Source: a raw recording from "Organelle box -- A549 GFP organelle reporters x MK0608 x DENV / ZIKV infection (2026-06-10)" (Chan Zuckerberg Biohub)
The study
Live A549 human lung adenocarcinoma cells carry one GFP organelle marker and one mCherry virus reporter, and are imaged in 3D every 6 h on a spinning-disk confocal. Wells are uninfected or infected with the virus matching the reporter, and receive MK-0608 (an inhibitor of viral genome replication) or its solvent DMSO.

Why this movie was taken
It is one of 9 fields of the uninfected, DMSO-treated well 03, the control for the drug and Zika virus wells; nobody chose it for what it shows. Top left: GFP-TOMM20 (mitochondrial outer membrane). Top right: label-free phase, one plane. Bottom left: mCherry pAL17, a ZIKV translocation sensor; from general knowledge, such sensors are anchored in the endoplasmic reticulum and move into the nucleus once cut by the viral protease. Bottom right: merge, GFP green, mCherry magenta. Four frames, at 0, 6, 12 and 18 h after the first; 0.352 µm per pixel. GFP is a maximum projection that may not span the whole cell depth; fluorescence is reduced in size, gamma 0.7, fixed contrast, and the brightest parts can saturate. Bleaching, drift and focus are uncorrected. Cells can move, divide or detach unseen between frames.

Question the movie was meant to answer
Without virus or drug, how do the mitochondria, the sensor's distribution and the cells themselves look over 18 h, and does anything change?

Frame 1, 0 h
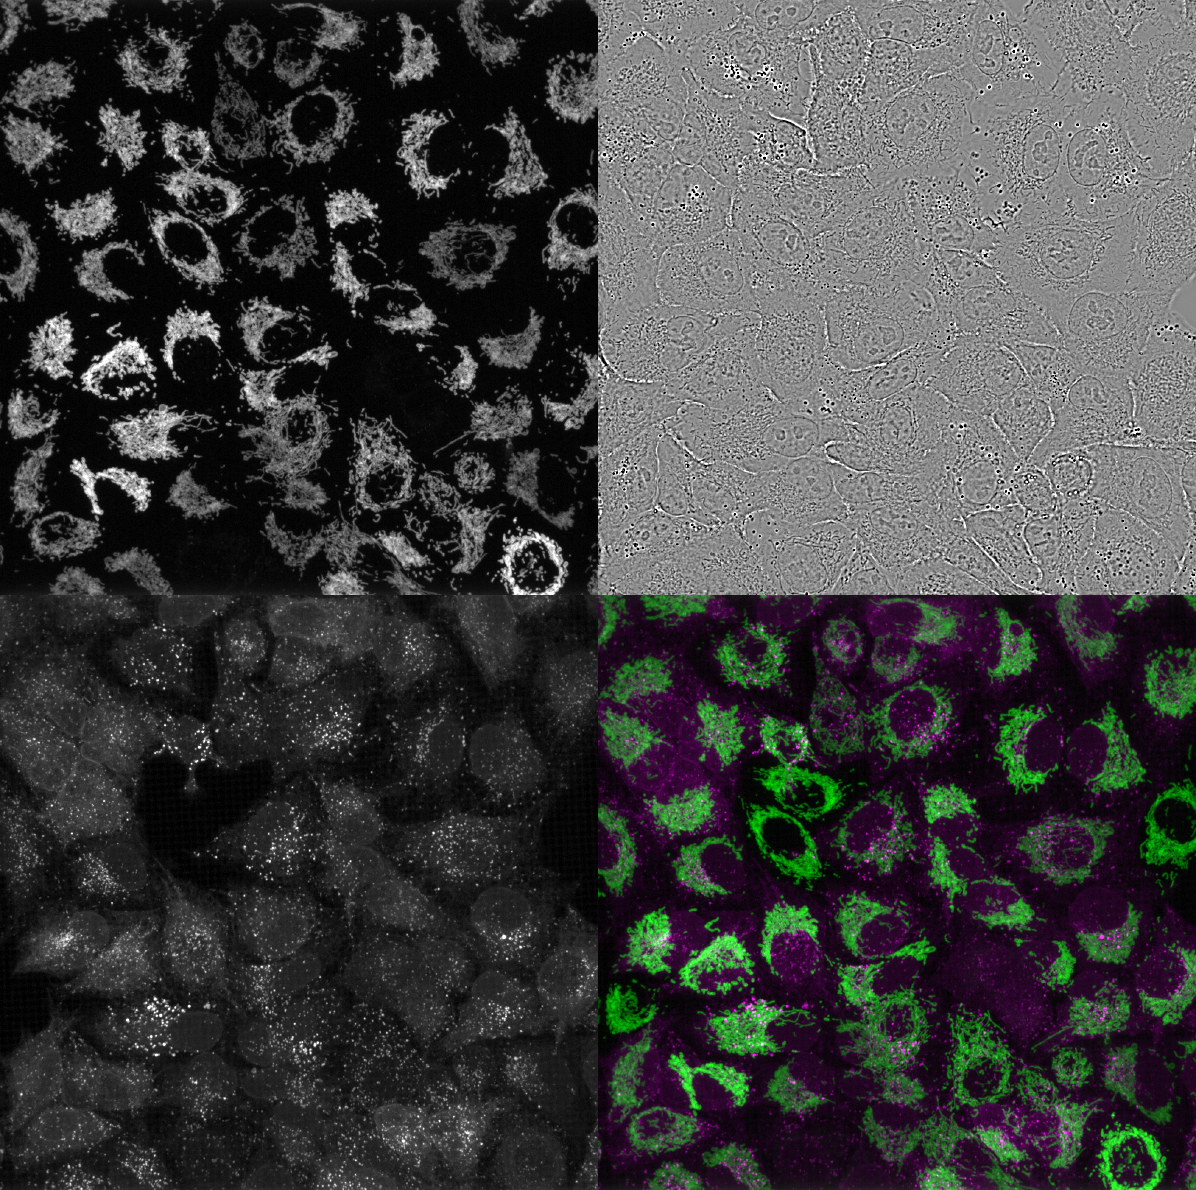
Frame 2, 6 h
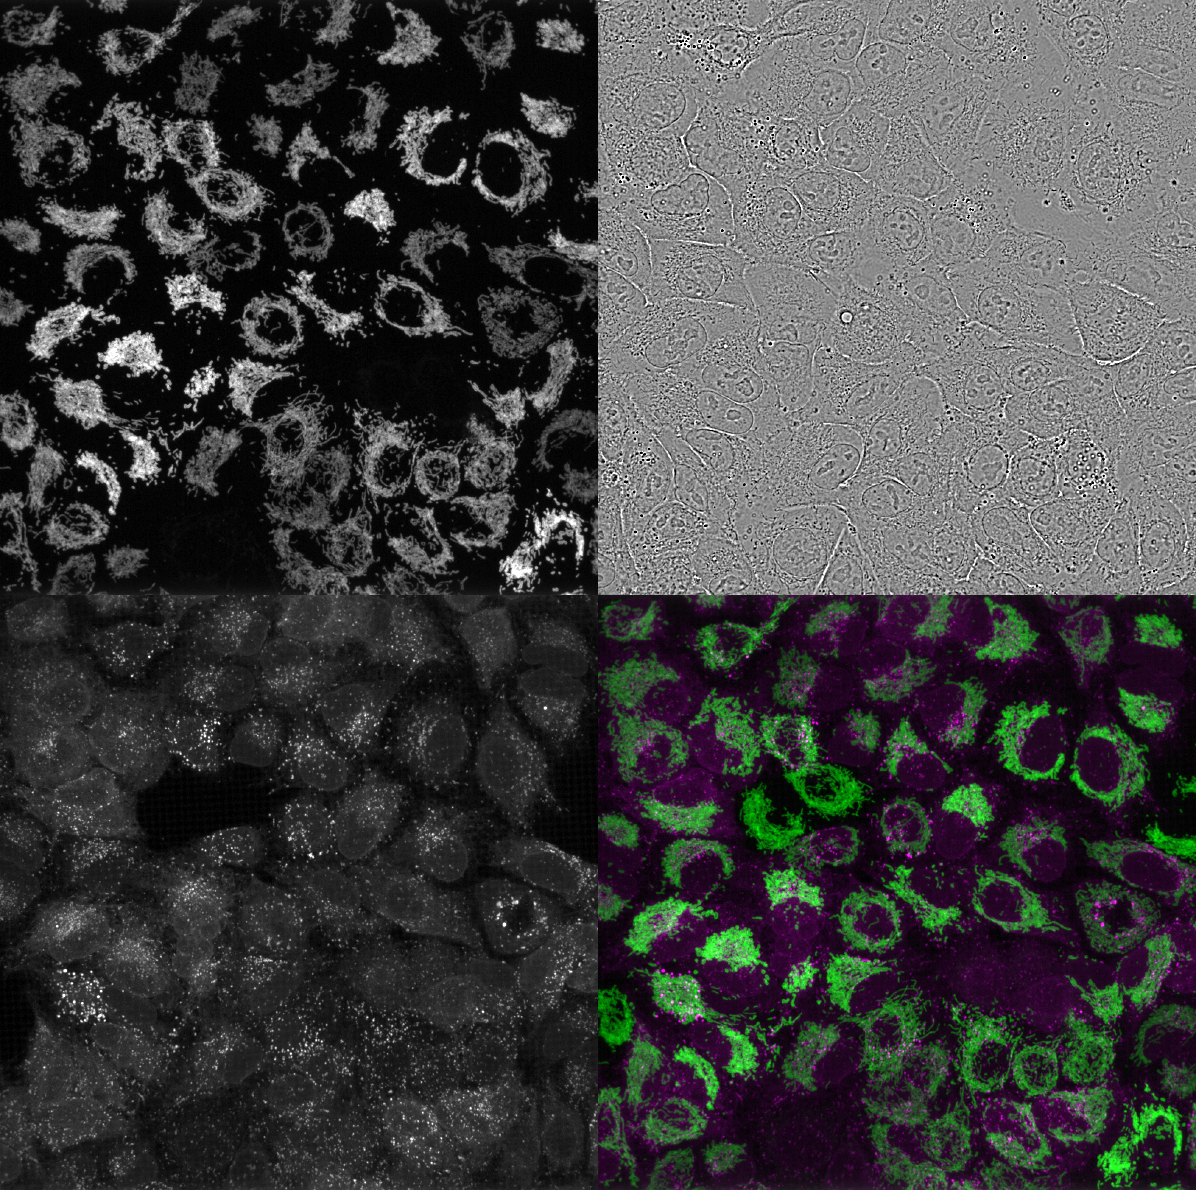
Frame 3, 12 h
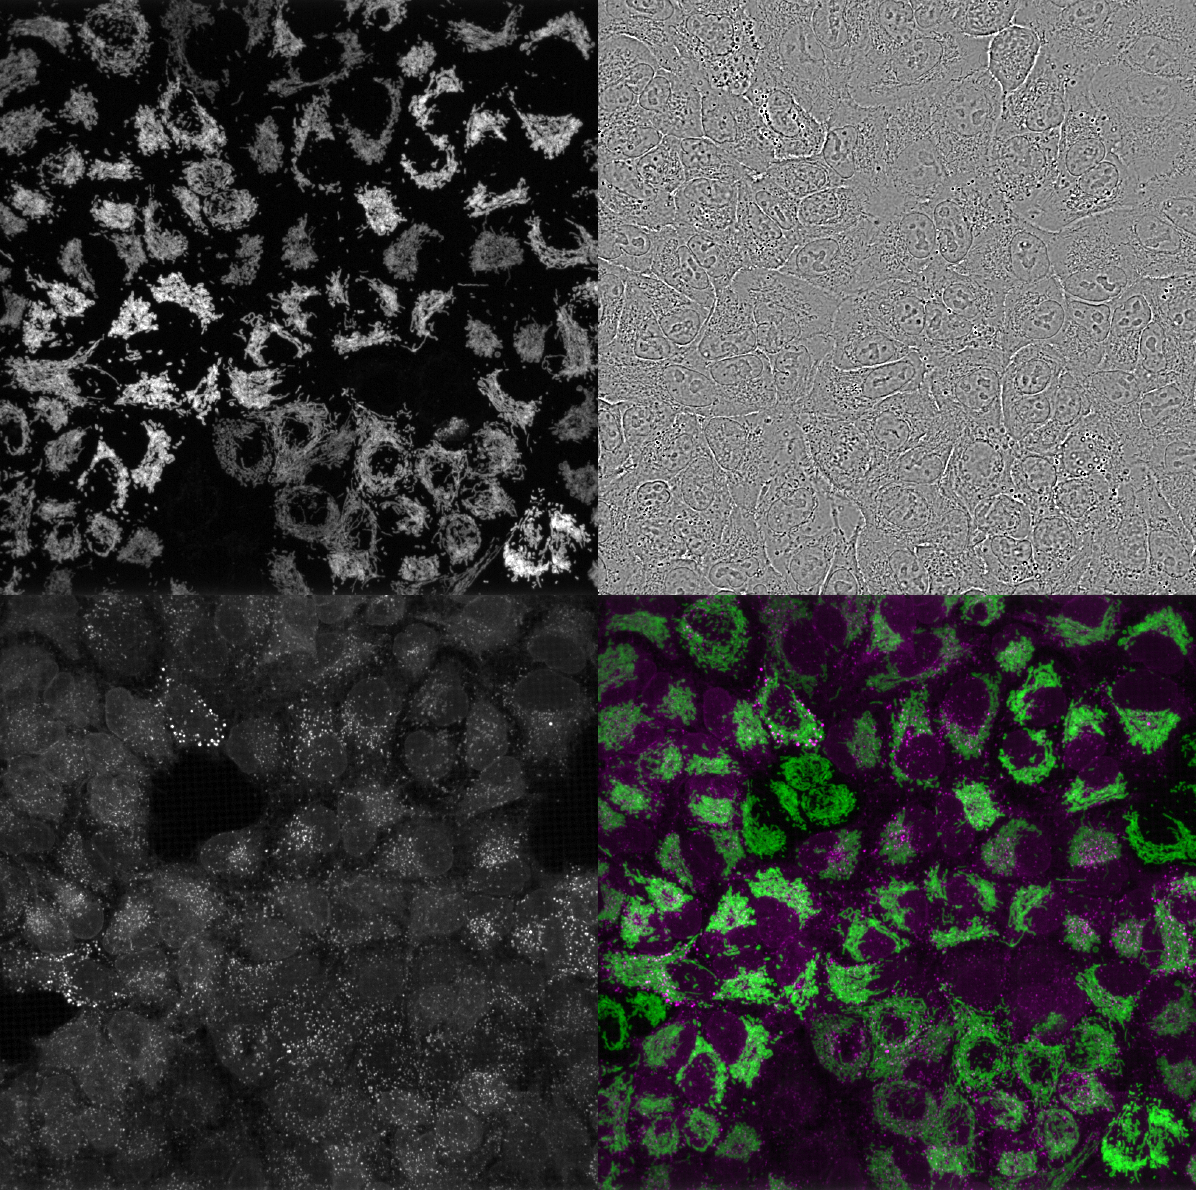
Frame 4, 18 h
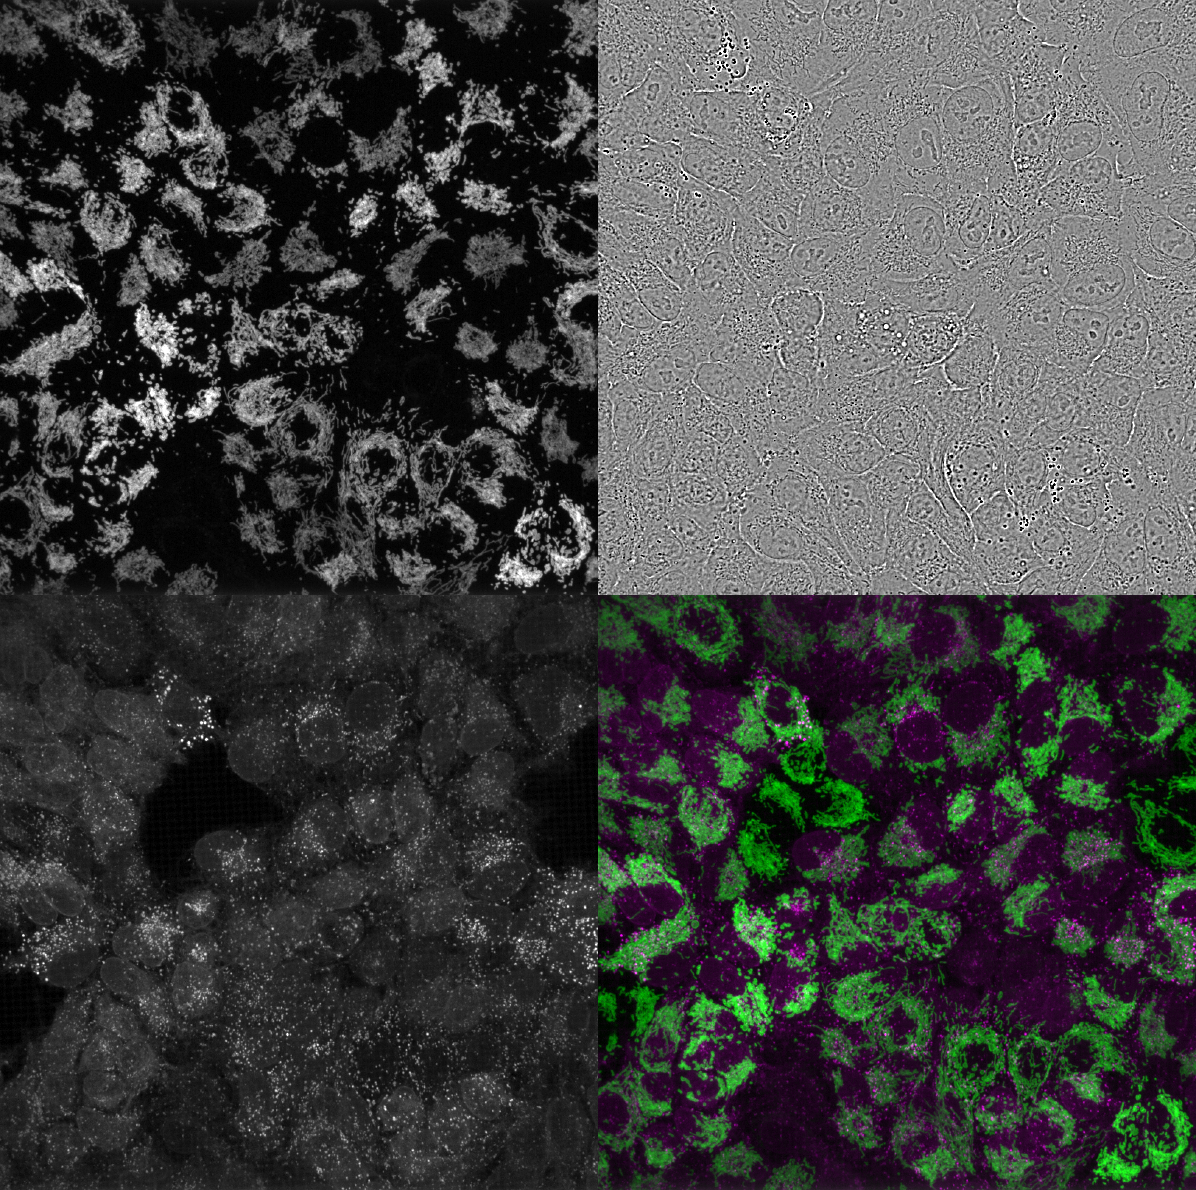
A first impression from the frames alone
Mitochondrial shape appears to track TOMM20-GFP level: strongly labelled cells have short, chunky mitochondria and weakly labelled cells long, thin tubules. Seen: a neighbouring group of weakly labelled cells keeps long, thin, widely spread tubules in all frames, while the brightest cells hold short, thick or granular pieces, most clearly at 12 and 18 h. The dim group stays together, as expected if expression level is inherited within a lineage. Known: overexpressed outer-membrane proteins can alter mitochondrial form. Inference: part of the morphology in this control may depend on reporter dose. That would bias fragmentation scores in infected or drug-treated wells if they contain a different mix of bright and dim cells. Alternatively, gamma and saturation make bright tubules look thicker, or the dim cells are simply flatter and better resolved.

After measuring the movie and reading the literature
Brighter TOMM20-GFP cells have slightly stubbier mitochondria
In these lung cancer cells, those carrying more of the green mitochondrial label were somewhat more often stubby (77 of 129 bright patches against 45 of 116 dim ones in untreated fields), but label level explains only about 3–10% of the variation in shape, and the films cannot show whether the label causes it.

What could not be tested comes first: there are no untagged or dye-stained cells and no dose series, so these films cannot show whether the reporter changes mitochondria.

The reader noticed that cells strongly labelled with TOMM20-GFP hold short, chunky mitochondria while a dim group keeps long thin tubules. That contrast is in the pixels. With display gamma undone and brightness and noise matched, isolated mitochondria in the dim group are thinner at all four times (2.8-3.0 against 3.4-3.8 px) and more elongated, most clearly at 12 and 18 h. Length differs only at 0 and 6 h.

It is not a strong rule. Other cells in the same frames, dimmer still, are stubby. Without the two named groups the aspect-ratio relation in this movie is no longer significant (-0.11, p=0.41), though width still rises with brightness (+0.29, p=0.03). Over six movies aspect ratio falls with brightness in 23 of 24 movie-frames, but only 4 are individually significant. In the four untreated fields 77 of 129 bright patches are stubby against 45 of 116 dim ones. The pooled correlations, about -0.19 and +0.19, exceed a null that keeps bright cells clustered. Brightness explains about 3-10% of the variation. Blind scoring agreed weakly overall, almost wholly through this movie, and texture coherence of whole mitochondrial clouds here went the other way.

Could the data processing have made it? Gain and clipping barely change measured shape, but gamma exaggerates chunkiness to the eye. The maximum projection is a real concern: one pixel of blur changes shape more than the whole effect. Two-dimensional haze, sharpness, area and crowding do not remove the relation in untreated fields, but in the drug-only field they halve the width relation, and they are poor stand-ins for height.

Cause is therefore inference. Shared cell state is my first choice (about 0.45), with reporter dose and cell height each about 0.25. Lineage sharing of both traits is not supported: neighbours resemble each other in brightness but not detectably in shape (1 of 24 movie-frames). The mCherry reporter does not track shape in the untreated fields but does in the drug-only field.

No paper accompanies the record, which does not say how the tag is expressed. The nearest paper opened shows that raising another outer-membrane protein, Porin, makes fly mitochondria smaller; the warning that overexpressed tags distort organelles is in print. What remains is a weak, uncaused correlation for one reporter in three wells. Brightness distributions are similar among the movies opened, so any bias between conditions should be small.

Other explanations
(1) Reporter dose alters shape: about 0.25. For: same sign in 23 of 24 movie-frames (37); survives a null preserving brightness clustering (36); mCherry does not track AR in DMSO fields. Against: only 4 of 24 significant; R2 3-10%; dim cells are often stubby; mCherry does track AR in the MK-0608 field (-0.24; 28); no untagged comparison.

(2) Cell height, focus or projection: about 0.25. For: a 1 px blur of dim cells alone cuts AR 2.31 to 1.79 and widens 3.35 to 5.23 px, more than the effect (36); in the MK-0608 field brightness goes with less sharpness (-0.31), and the width relation falls from +0.17 to +0.10 with sharpness and haze as covariates, +0.08 with area and fill too (37). Against: in DMSO fields the same covariates change nothing (AR -0.19 to -0.24, width +0.19 to +0.22; 37). But these 2D proxies barely predict AR (-0.03, +0.02), so this is a weak control and height stays open.

(3) Gamma, saturation or gain: <0.05 as whole cause. 2.5x gain with clipping: AR 2.31 to 2.26, width 3.35 to 3.45. Adding gamma: 2.15 and 3.57 (36), so the displayed movie exaggerates the contrast.

(4) Geometry: wider tubules put more membrane in a pixel; too small, since width differs about 11% between extreme quartiles and intensity 2.2-fold (21, inference).

(5) Lineage or local neighbourhood sharing both traits: possible for the two named groups, not supported generally (37).

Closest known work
Nearest opened: PMC2951900 (passages read, 29). Drosophila Porin overexpression gives smaller, fragmented mitochondria, loss gives elongated ones. Same: level of an outer-membrane protein and mitochondrial shape. Differs: another protein, fly muscle, genetic manipulation showing cause. Left as new here: only a weak cell-to-cell correlation for a TOMM20-GFP reporter in A549, without cause.

PMC4402611 (passages read, 35): states that overexpressed tagged proteins can cause aberrant organelle morphology; knock-in cells have a narrow expression distribution. Same: the general concern. Differs: the passages read show no per-cell TOMM20 dose-shape relation.

PMC8301041 (passages read, 26): Tom20 abundance higher in perinuclear than peripheral mitochondria; gradients lost in hyperfused networks. Same: Tom20 level and network state. Differs: within cells, not between them.

PMC9707766 (passages read, 27): mCherry-TOM20-N overexpression and autolysosomal mislocalisation with ATP13A2; no dose-shape measure in passages read.

PMC12330931 (keyword passages, 30): TOMM20 overexpression and OXPHOS in sarcoma cells; no morphology result in those passages.

PMC13762018 (abstract only, 16): high glucose raises TOMM20 abundance and mitochondrial cross-section in HEK293. Same: co-variation; differs: whole cultures. Illustrates a common-cause route.

From memory only, not found by search (33): old work on Tom20 overexpression causing mitochondrial clustering.

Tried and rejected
A first coarse ridge mask merged tubules and the first patch map missed cells (15); both replaced. Whole-cloud measures (coherence, FWHM, skeleton length) gave mixed signs (20); in main, coherence ROSE with brightness in all four frames (+0.07 to +0.23), against the claim, so isolated mitochondria were used. That choice was made after seeing those results. Isolated objects are peripheral and few per patch; dense perinuclear mitochondria are not measured. Ordinary permutation p values (23) ignore repeated cells and clustering; replaced by a torus shift held constant across frames (36). The length relation weakens with haze, sharpness, area and fill as covariates (all movies -0.16 to -0.09; 37) and is absent in main.

Positive control is only partial: in the ZIKV movie ridge linearity falls 0.832 to 0.799 (p<0.0001) but AR only 2.34 to 2.19 (p=0.11); two uninfected fields also lose AR over 18 h (main p=0.004, other2 p=0.013) (28). Blind scores agree with AR and linearity at 0.48-0.49 but not with FWHM (-0.10) (23).

Withdrawn: my earlier favoured account that neighbours share both brightness and shape (37). Lineage tracking not attempted at 6 h spacing. Well D5 not opened.

